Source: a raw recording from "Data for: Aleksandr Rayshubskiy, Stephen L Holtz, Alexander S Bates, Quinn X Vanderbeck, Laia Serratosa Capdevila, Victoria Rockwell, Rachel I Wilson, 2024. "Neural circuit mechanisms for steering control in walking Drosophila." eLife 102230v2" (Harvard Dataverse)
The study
It concerns steering control in walking Drosophila. This part of the deposit holds 177 two-photon trials of the central complex, from four experimental and four control flies. File labels suggest pump puffs (presumably ATP) meant to activate P-EN1 neurons through the channel P2X2 while E-PG compass neurons are imaged; controls lack the P-EN1 driver. All of this is inferred.

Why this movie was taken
It is one trial of many, from experimental fly 23, inferred to be tethered on a ball; it was not chosen for what it shows. Top: green is channel 1 (inferred GCaMP6f in E-PG neurons), magenta the red detector (source unknown). Bottom: green dF/F, black-red-yellow-white for 0 to 2.3, relative to each pixel's 20th percentile. 250 frames, 0.2421 s each, 60.5 s in all. Inferred puffs at 7.8, 23.3, 43.4 and 47.6 s; substance, dose and site unrecorded. Each frame averages 3 volumes of 16 planes (nominal step 5 µm), so depths overlap. Smoothed, no motion correction: brain movement can change dF/F, and mottling in dim areas may be noise. Neuropil, orientation and scale unknown; walking not shown.

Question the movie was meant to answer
Does the green signal change in level or position during the trial, and is any change related in time to the puffs?

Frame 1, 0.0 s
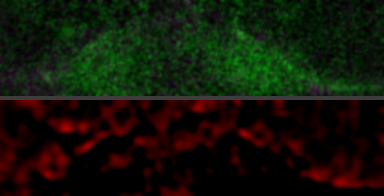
The E-PG compass neurons are probably the cells reporting here, through GCaMP6f, whose fluorescence rises with calcium and so follows firing with a lag of some tenths of a second. In other work, each E-PG neuron links one wedge of the ring-shaped ellipsoid body to one glomerulus of the handlebar-shaped protocerebral bridge, and activity in the ring forms a single bump that tracks heading (PMC5440168). P-EN1 neurons combine heading with turning signals and push the bump round as the fly rotates. If the puffs deliver ATP to P-EN1 cells carrying P2X2, these cells should depolarise and excite their E-PG partners, shifting or reshaping the bump.

Before any puff, the labelled neurites form two broad territories with a dimmer middle, one brighter and tapering into a thin strand. This best suits two sides of the ellipsoid body around its central hole, with the lower part of the ring cut off by the field edge; a fly imaged the same way in this deposit shows a nearly complete ring. The strand is probably a bundle of neurites leaving the ring. Calcium looks near its low baseline: dF/F is almost absent inside both territories, and no compact bump stands out, though one could lie in the hidden part. The weak elevation lies mostly along their borders, where the slight displacement of the brain in this first frame explains it better than firing.

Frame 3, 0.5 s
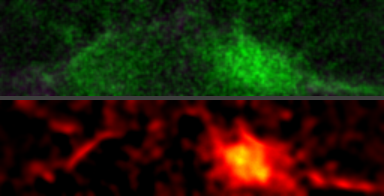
E-PG neurons in the brighter territory have raised their calcium within half a second, most likely because they started firing or fired faster. The rise is faint and patchy at 0.2 s, then merges by 0.5 s into one broad patch with dF/F above 1 at its core, so GCaMP6f there has roughly doubled over its local baseline. It builds in place rather than travelling in from a neighbour, and the opposite territory stays low. A shift of the brain would hardly brighten a whole interior like this; the lingering signal along the opposite border and the thin strand fits displacement better.

This comes over 7 s before the first inferred puff, so it is spontaneous or driven by the fly's own behaviour or senses, and later rises must be judged against it. The one-sidedness suits a single bump on one side of the ellipsoid body ring; in the protocerebral bridge a matching bump would be expected in the other half.

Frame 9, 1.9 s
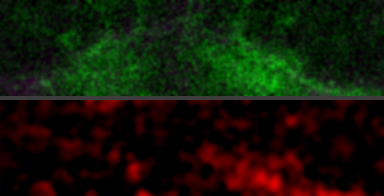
The E-PG neurons in the active territory probably fired a brief burst and then fell quiet. Their calcium climbs to a peak at 0.7 s, with dF/F of roughly 1.5 to 2 at the core, then falls steadily to a patchy remnant by 1.9 s. The rise took about half a second and the fall more than twice as long. GCaMP6f usually decays within some tenths of a second, so the tail suggests that firing tapered rather than stopped at once, though averaging three volumes per frame also blurs it.

The patch mostly fades in place. The slight weighting toward the strand late on could be residual activity or tissue shift, since the border and strand signals also change. No comparable rise appears in the opposite territory, so activity did not visibly hand over to it; a bump could have left the imaged region, or its firing could simply have dropped. All this precedes the first puff by almost 6 s, so large transients need no puff.

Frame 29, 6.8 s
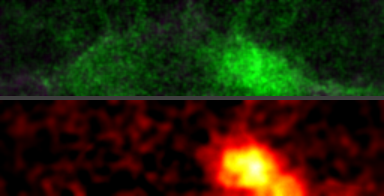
The E-PG neurons in the active territory pass through weak, fluctuating activity, then fire a second full burst stronger than the first. Their calcium does not simply decline: after a low at 2.2 s it rises again in place to a dF/F near 1 at 3.2 s, sinks to near the surrounding flicker by 3.9 to 5.3 s, lifts briefly to about 0.9 near 5.7 s and dips at 6.1 s. It then jumps to above 2 at the core by 6.8 s, and GCaMP6f brightens in the raw signal too, so firing explains this better than noise. Activity fills most of the territory, with a weaker lobe toward the strand, and no bump is seen approaching from the opposite territory, which stays low.

The same population has been recruited repeatedly, which could mean that a heading bump returned here from outside the imaged region or that shared excitatory input rose. Without the walking record these cannot be separated. The surge begins about a second before the inferred 7.8 s puff, so if that timing is right the puff did not cause it, and any response then will start from an already raised level.

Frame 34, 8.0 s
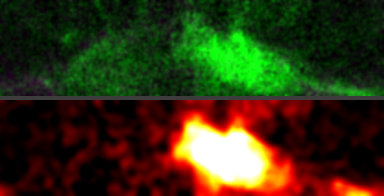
The E-PG neurons in the active territory go from a plateau to a much stronger response that recruits neurites nearer the dim middle. Their calcium holds or dips slightly until 7.3 s; at 7.5 s the active patch reaches toward the middle while the lobe near the strand weakens. By 7.8 s the core exceeds the 2.3 dF/F ceiling, and by 8.0 s two peaks rise from its upper edge. The opposite territory stays low.

The steep rise coincides with the inferred puff, as expected if P2X2 depolarised P-EN1 cells and these excited E-PG partners. But the shift toward the middle appears one frame earlier, so a bump already moving with a turn could also explain it, and the puff may only have added to it. Clear brightening in the raw GCaMP6f signal favours real firing. The strand also brightens, perhaps from active neurites, though a puff-induced tissue shift could contribute there.

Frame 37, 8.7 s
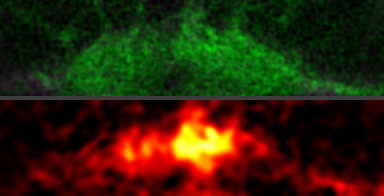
The E-PG neurons in the active territory hold their strong response until about 8.3 s, then calcium falls quickly while activity spreads across the dim middle into the opposite territory for the first time. Neurites far from the middle lose signal first. By 8.7 s the remaining peak, near dF/F 2, sits close to the middle, and the inner part of the opposite territory has risen over three frames to patches around 1.

This weakens the idea that the opposite side stays silent. It suits a heading bump displaced sideways, with new E-PG cells excited as broad inhibition silences the old ones, and the timing within a second of the inferred puff fits P-EN1 drive. The shift had begun before the puff, however, and a turn could do the same. Transient streaks along the opposite border and strand suggest the tissue also moved, so displacement or a focus change may contribute to the apparent spread and the rapid loss.

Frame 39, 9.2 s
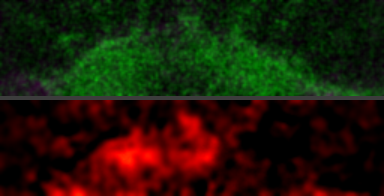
The E-PG neurons near the middle have probably almost stopped firing, leaving weak activity now weighted toward the opposite territory. Their dF/F drops from about 2 to about 1 in a single frame, at 9.0 s, and to roughly 0.8 by 9.2 s. Halving in a quarter of a second is about as fast as GCaMP6f decay usually allows, so firing must have fallen abruptly, unlike the tapering first burst. The inner opposite territory instead holds near 1 and merges into a broader patch, while most of the originally active territory is back near baseline.

This continues the sideways shift, as if inhibition were silencing the old position. But the opposite neurons gain little, so the change is more a collapse around the middle than a full-strength bump moving across. Broad inhibition or fading puff-driven excitation could explain that. The dark rim and bright lower edge of the opposite territory suggest displacement still contributes.

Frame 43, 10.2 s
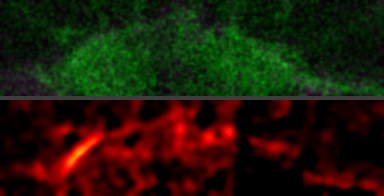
The E-PG neurons of the opposite territory weaken but do not clearly fall silent, while those by the dim middle briefly hold on. Signal in the opposite interior roughly halves within one frame by 9.5 s, as neurites by the middle stay near dF/F 1. By 9.7 s their patch extends faintly back toward the originally active territory, then breaks up by 10.0 s as the opposite interior partly recovers.

The brain also jerks here: between 9.7 and 10.2 s all labelled structures jump together, first one way and then back past their usual place, one of the largest movements so far. The dip and the backward extension therefore cannot be read confidently as a reversing bump. The bright streak along the opposite territory's outer border from 10.0 s appears with this jump and is displacement rather than E-PG firing. The straight-edged dark area in the originally active territory is not anatomical either.

The originally active territory is close to baseline by 10.2 s, so its neurons are probably firing little. About 2.4 s after the inferred puff, its strong activity has not returned; a bump held elsewhere in the ring or a general drop in firing could both explain that.

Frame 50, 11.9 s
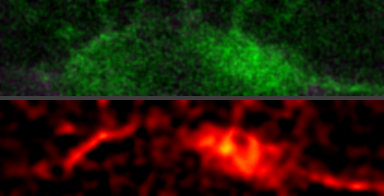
The E-PG neurons of the opposite territory are again weakly active, and activity then passes across the middle to rebuild in the originally active territory. By 10.4 s GCaMP6f rises through the opposite interior to roughly 0.7 to 0.9 dF/F, and it persists at 10.7 s when the brain is back in its usual place and the border streak has almost gone, so displacement alone explains it poorly.

By 11.4 s the signal there has withdrawn and a patch on the near side of the originally active territory has sharpened; it then spreads outward to about 1.5 by 11.9 s, with clear raw brightening, while the opposite interior falls quiet. This order suits a heading bump returning, with inhibition silencing the position it left, though separate rises and falls could look similar. It comes about 3 to 4 s after the puff, so a turn is at least as likely as lingering P-EN1 drive. The border and strand streaks reappear together from 11.2 s as the tissue shifts again, so they are displacement.

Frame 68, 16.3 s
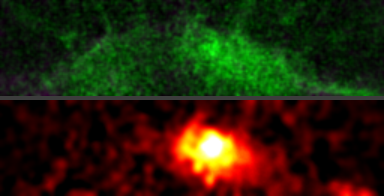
The E-PG neurons of the originally active territory keep firing for over four seconds, in waxing and waning episodes, then concentrate their activity into a compact peak near the middle. Their dF/F peaks above 2 at 12.4 s, sinks to about 1 by 13.1 s and rebuilds closer to the middle, to almost 2 by 13.9 s. A further episode on the outer side at 15.3 s then gives way to inner neurites, whose peak exceeds 2.3 at 16.3 s with a matching raw GCaMP6f spot, while the outer neurites fade. The opposite territory stays low throughout.

This rounded peak looks more like the bump known from other work than the earlier broad patches did, and its inward shift suits a small heading change with inhibition sharpening the edges. A rise in shared excitatory drive is also possible. Coming about 8.5 s after the first inferred puff and 7 s before the next, it is probably spontaneous or behavioural, which weakens the case that the 8.0 s surge needed the puff.

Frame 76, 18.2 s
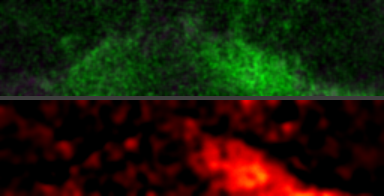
The E-PG activity peak now moves as a unit away from the middle, then weakens, which is the most bump-like behaviour so far. It dips slightly but stays near the middle until 17.0 s, with dF/F around 2. By 17.3 s calcium is high both there and in neurites further out, and by 18.0 s the inner neurites have faded, leaving the core near 1.7 on the outer side. The raw GCaMP6f brightness shifts the same way while the labelled outline largely holds, so displacement is unlikely to explain the shift.

In other work, P-EN1 neurons drive such shifts during turns by exciting E-PG cells ahead of the bump, while broad inhibition silences those behind. That probably happens here without puff drive, about 9 to 10 s after the first puff and 5 s before the next. The core then drops to about 1.2 by 18.2 s, so firing probably fell or the bump began leaving the imaged region. The bright edge toward the strand could be that departure or tissue movement; the opposite territory stays quiet.

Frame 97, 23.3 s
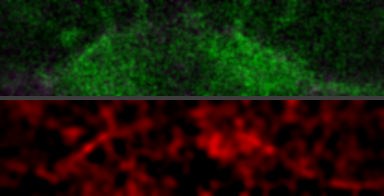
The E-PG neurons of the originally active territory fall nearly silent, then fire one of their strongest bursts and quieten again, all before a second puff could have acted. Their calcium is close to baseline by 19.0 s, recovers weakly across the territory by 19.9 s and exceeds 2.3 dF/F over a broad core by 20.9 s, with clear raw GCaMP6f brightening. Rivalling the 8.0 s surge without a puff, this burst further weakens the case that the first puff was needed.

The peak then lies further out at 21.6 s and nearer the middle at 22.4 s, with a second lobe outside it, probably a bump shifting back and forth with small turns, though uneven excitation could look similar. By 23.3 s only about 0.7 remains, so firing probably dropped before the inferred puff. The opposite interior rises faintly, but its border streak suggests tissue movement. Any response to this puff will start from a low level, making it a cleaner test than the first.

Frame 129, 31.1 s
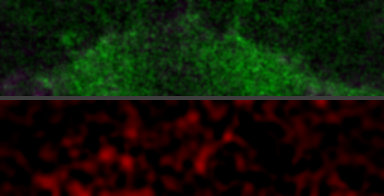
E-PG activity appears at the lower edge of the imaged middle just after the second inferred puff, while the originally active territory goes silent. That edge is at baseline at 23.3 s, rises by 23.6 s, reaches a dF/F near 2 at 24.1 s and fades over about two seconds, with raw GCaMP6f brightening. The labelled outline hardly moves while it appears, so sideways tissue movement does not explain it, though a change of depth is not excluded. If the dim middle is the hole of the ellipsoid body, this edge belongs to the lower part of the ring, mostly outside the field. Puff-driven P-EN1 cells probably excite E-PG neurites there while inhibition silences the rest. A thin arc at the territory's outer border brightens and fades with it, perhaps a neurite of the same cells.

Calcium returns to the originally active territory from 25.3 s, outer and lower parts first, and reaches about 0.9 by 26.0 s, as if the bump were leaving the driven position. By 26.6 to 27.2 s that territory is silent and the opposite interior holds about 0.6 to 0.8, perhaps the bump on the other side. A large brain movement at 27.5 to 28.7 s explains the border streaks then. A modest rise, drifting toward the middle and peaking above 1 near 30.1 s, has gone by 31.1 s.

The former bump was already fading before the puff, so only the new position is a clear response.

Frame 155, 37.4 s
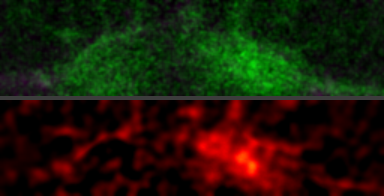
The E-PG neurons of both territories stay mostly quiet for about three and a half seconds, then each side becomes weakly active in turn. Until 34.5 s their dF/F rises clearly above the surrounding flicker only in a brief episode at 33.8 s, to about 0.7 in the originally active territory. In other work bump amplitude varies with turning speed (PMC5440168), so the fly may have been turning little, or the bump may have lain in the part of the ring outside the field.

From 34.7 to 35.2 s calcium rises in the opposite interior to about 0.8 in patches, while much of the originally active territory is near zero. That signal has faded by 36.4 s. By 37.4 s the originally active territory reaches about 1.1, with clear raw GCaMP6f brightening, so its neurons are probably firing again.

This order resembles the sequence at 10.4 to 11.9 s and suits a bump changing sides, but both sides are near baseline for about a second between the two rises, so no crossing is seen. Coming 14 s after the second puff and 6 s before the third, the rise is probably spontaneous or behavioural.

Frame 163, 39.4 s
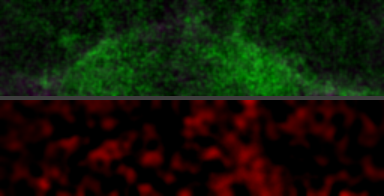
The E-PG neurons of the originally active territory fire a further short burst, strongest on the side nearer the middle, and then fall almost quiet. Their calcium dips to a dF/F near 0.9 at 38.1 s and climbs to about 1.7 by 38.4 s, while outer neurites rise less. It stays near 1.5 at 38.6 s, sinks to about 0.9 by 39.1 s and is mostly below 0.5 at 39.4 s. The fast rise suggests a sudden increase in excitation, and the slower fall is compatible with GCaMP6f decay after firing dropped sharply.

The inward weighting could reflect a small bump shift, but the signal fades largely in place and the opposite interior does not take over. A drop in shared excitation, or a bump leaving the imaged region, would fit better than a handover. The third puff is still 4 s away, so this episode is another spontaneous or behavioural one, and the population is again near baseline.

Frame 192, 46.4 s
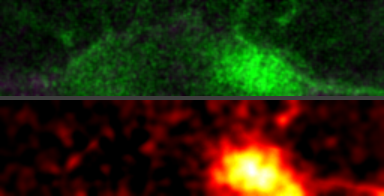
The E-PG neurons respond to the third inferred puff with activity at the lower edge of the imaged middle, then the originally active territory fires a burst almost as strong as the 8.0 s surge. Before the puff, calcium rises weakly across the opposite interior, to about 0.7 at 41.8 to 42.8 s, perhaps a faint bump there.

Within half a second of the puff that signal has subsided, the originally active territory is near zero, and the lower edge climbs to about 1.2 at 44.0 s and 1.7 at 44.5 s, fading by 45.5 s. The second puff was followed by the same pattern in the same place, with the same thin arc on the outer border, although the activity beforehand was different. The labelled outline again stays almost still as the edge brightens. Puff-driven P-EN1 cells therefore probably excite one fixed group of E-PG neurites in the lower ring, while inhibition silences others.

From 45.5 s calcium rebuilds in the originally active territory, its outer part included, and by 46.4 s it reaches about 2.3, with strong raw GCaMP6f brightening, a bright strand and a lit spot above the territory, probably active neurites. This could be the bump returning 3 s after the puff, but similar bursts have occurred without one. The fourth puff will meet a high baseline.

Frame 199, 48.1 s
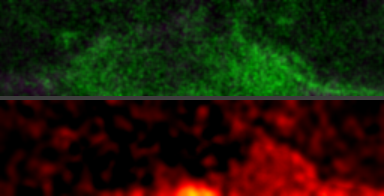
The E-PG neurons of the originally active territory sustain their strong burst until the fourth inferred puff, then lose it abruptly as activity appears at the lower edge of the imaged middle. Their calcium peaks around 47.1 s, with a core beyond 2.3 dF/F, and is slightly weaker at 47.6 s. It falls to roughly 1.8 by 47.9 s and 0.7 by 48.1 s, with matching loss of raw GCaMP6f brightness. Meanwhile the lower edge begins to rise at 47.9 s and reaches about 1.5 by 48.1 s.

The same edge lit up after the second and third puffs, and at no other time this strongly, so the pattern is linked to the puffs. Three different starting states, a fading bump, weak opposite activity and now a full bump, all end in one place. P-EN1 drive probably recruits E-PG neurites of the lower ring, mostly outside the field, while broad inhibition silences the old bump. The last drop is about as fast as GCaMP6f decay allows, so firing must have stopped almost at once. The outline does not shift as the signal changes place, and the spot above the territory was lit only during this burst, so its fading suits neurites of the same cells falling silent. Two control trials without the P-EN1 driver show no such step after their puffs, which favours the channel over a mechanical effect, although puff placement may have differed.

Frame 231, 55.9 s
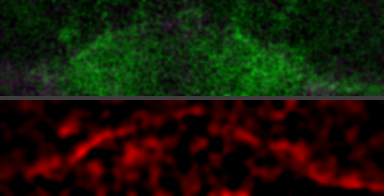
The E-PG neurons of the originally active territory stay silent for about two seconds after the fourth inferred puff, recover in one more burst, then go quiet. At 48.4 s their dF/F is near zero while the lower edge of the imaged middle peaks near 1.7; at 49.3 s that edge still holds about 1, and it fades by 50.1 s. By 50.8 s the territory reaches about 1.5 with clear raw GCaMP6f brightening; calcium then falls to about 0.6 at 52.0 s and near baseline by 53.7 s.

Silence with a lit lower edge, then recovery about 2 to 3 s after the puff, repeats what followed the second and third puffs, although the second recovery was weaker. P-EN1 drive probably pins the bump in the lower ring until the drive wears off and the compass circuit moves it on. The thin arc on the outer border again brightens and fades with the edge, so it is more likely an active neurite of those cells than tissue bulging.

A compact spot beside the opposite territory at 50.5 to 51.5 s could be one active neurite. A large brain movement at 51.5 to 52.7 s accounts for the border streaks and blurs the burst's decline. At 53.7 to 53.9 s the lower edge glows weakly, less than half as bright as after the puffs, while both territories are low; a bump may visit that sector unprompted. By 55.9 s most E-PG neurons in view are probably firing little.

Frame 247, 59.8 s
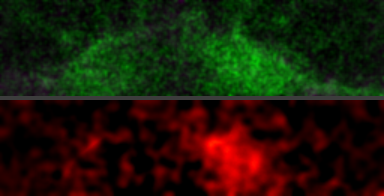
The E-PG neurons of the originally active territory fire again, weakly and unevenly, 9 to 12 s after the last inferred puff. From near-silence at 56.6 s, their dF/F climbs to about 0.7 to 0.8 over the lower part by 57.1 s and fluctuates around that level through 58.6 s, with raw GCaMP6f brightening. At 59.0 s this falls away, leaving only a faint patch nearer the middle; by 59.8 s calcium has rebuilt to about 0.9 in a broader patch reaching that inner side. The opposite territory stays low. This could be a weak bump shifting inward with a small turn, or two separate rises in excitation.

The recovery is probably spontaneous or behavioural, and peaks well below the earlier bursts. The lower edge of the imaged middle stays near baseline throughout, so activity in the imaged territory does not by itself light that edge. This supports the earlier reading that the strong lower-edge responses belong to the puffs. Level and position clearly also vary on their own.

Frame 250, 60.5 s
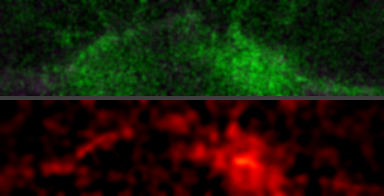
The E-PG neurons of the originally active territory end the trial still moderately active, with their calcium drawn into a narrower patch away from the middle. The inner neurites that were near 0.9 dF/F at 59.8 s drop within one frame, while the core rises slightly to about 1.1 and holds there to 60.5 s; raw GCaMP6f dims on the inner side too. The inward spread at 59.8 s was therefore brief. A weak bump shifting outward and sharpened by inhibition would fit, but so would uneven firing or slight tissue movement. The weak patches toward the middle at 60.5 s are less reliable, because the opposite border streak returns with them, suggesting displacement.

This activity comes nearly 13 s after the last puff, so it is probably spontaneous or behavioural. Over the trial, E-PG calcium changes in both level and position, often without a puff. The quiet territory with a strongly lit lower edge stands apart, because it appeared only after the second, third and fourth puffs and always in the same place.

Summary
E-PG neurons, probably the cells imaged, form the fly's heading compass. In other work, their activity forms one bump in the ring-shaped ellipsoid body, which P-EN neurons shift during turns (PMC5440168). The field probably shows the upper part of that ring, with its lower part cut off. Here E-PG calcium rose and fell in bursts, mostly on one side. It burst at 0.7 and 6.8 s, before any puff, and surged at 8.0 s near the first. Activity spread across the middle at 8.7 s and rebuilt on its usual side by 11.9 s. A compact peak at 16.3 s moved away from the middle by 18.0 s, and another burst came at 20.9 s. After each of the last three puffs, activity appeared at the lower edge of the imaged middle within about half a second, while the usual territory fell or stayed silent for about 2 s. Between and after them came bursts at 38.4, 46.4 to 47.6 and 50.8 s, and moderate activity at 60.5 s. Brain movements near 10, 28 and 52 s produced border streaks but not the puff responses.

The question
Yes. E-PG calcium changes in level (near baseline at 39.4 s, above 2.3 dF/F at 16.3 s) and position (across the middle at 8.7 s, away from it from 17.0 to 18.0 s), often without a puff. One change is also tied to the puffs: the lower edge reached a mean dF/F of 0.9 to 1.05 after the second, third and fourth puffs and never exceeded 0.4 at other times. All eight puffs in two further experimental trials, one from this fly, raised the same part of the field, and two control trials without the P-EN1 driver showed no such step. This fits P2X2-driven P-EN1 cells exciting E-PG neurons. A depth shift or different puff placement in controls is not fully excluded. The first puff is the exception: the burst began at 6.8 s and the shift at 7.5 s, before it, and the edge rose only to about 0.4.

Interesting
First, three puffs sent activity to the same place from different starting states: a fading bump, weak opposite activity and a full bump. The driven P-EN1 cells may pin the bump at a fixed sector rather than rotate it by a fixed step. Confidence is moderate; imaging the whole ring while moving the puff along the protocerebral bridge would test it.

Second, activity returned to the usual territory 2 to 4 s after each puff, after the second and third with its outer part included from the start. The bump may be moving on once the drive ends. Confidence is low to moderate, because spontaneous bursts are frequent; decoding bump position round the whole ring, with the ball record, would test it.

Third, the usual territory carried nearly all strong spontaneous activity, although both sides are labelled. The fly may have kept a narrow range of headings, and quiet periods may be times when the bump lay in the unseen lower ring. I am confident of the asymmetry, not its cause; rotating a visual cue through all headings would separate these.

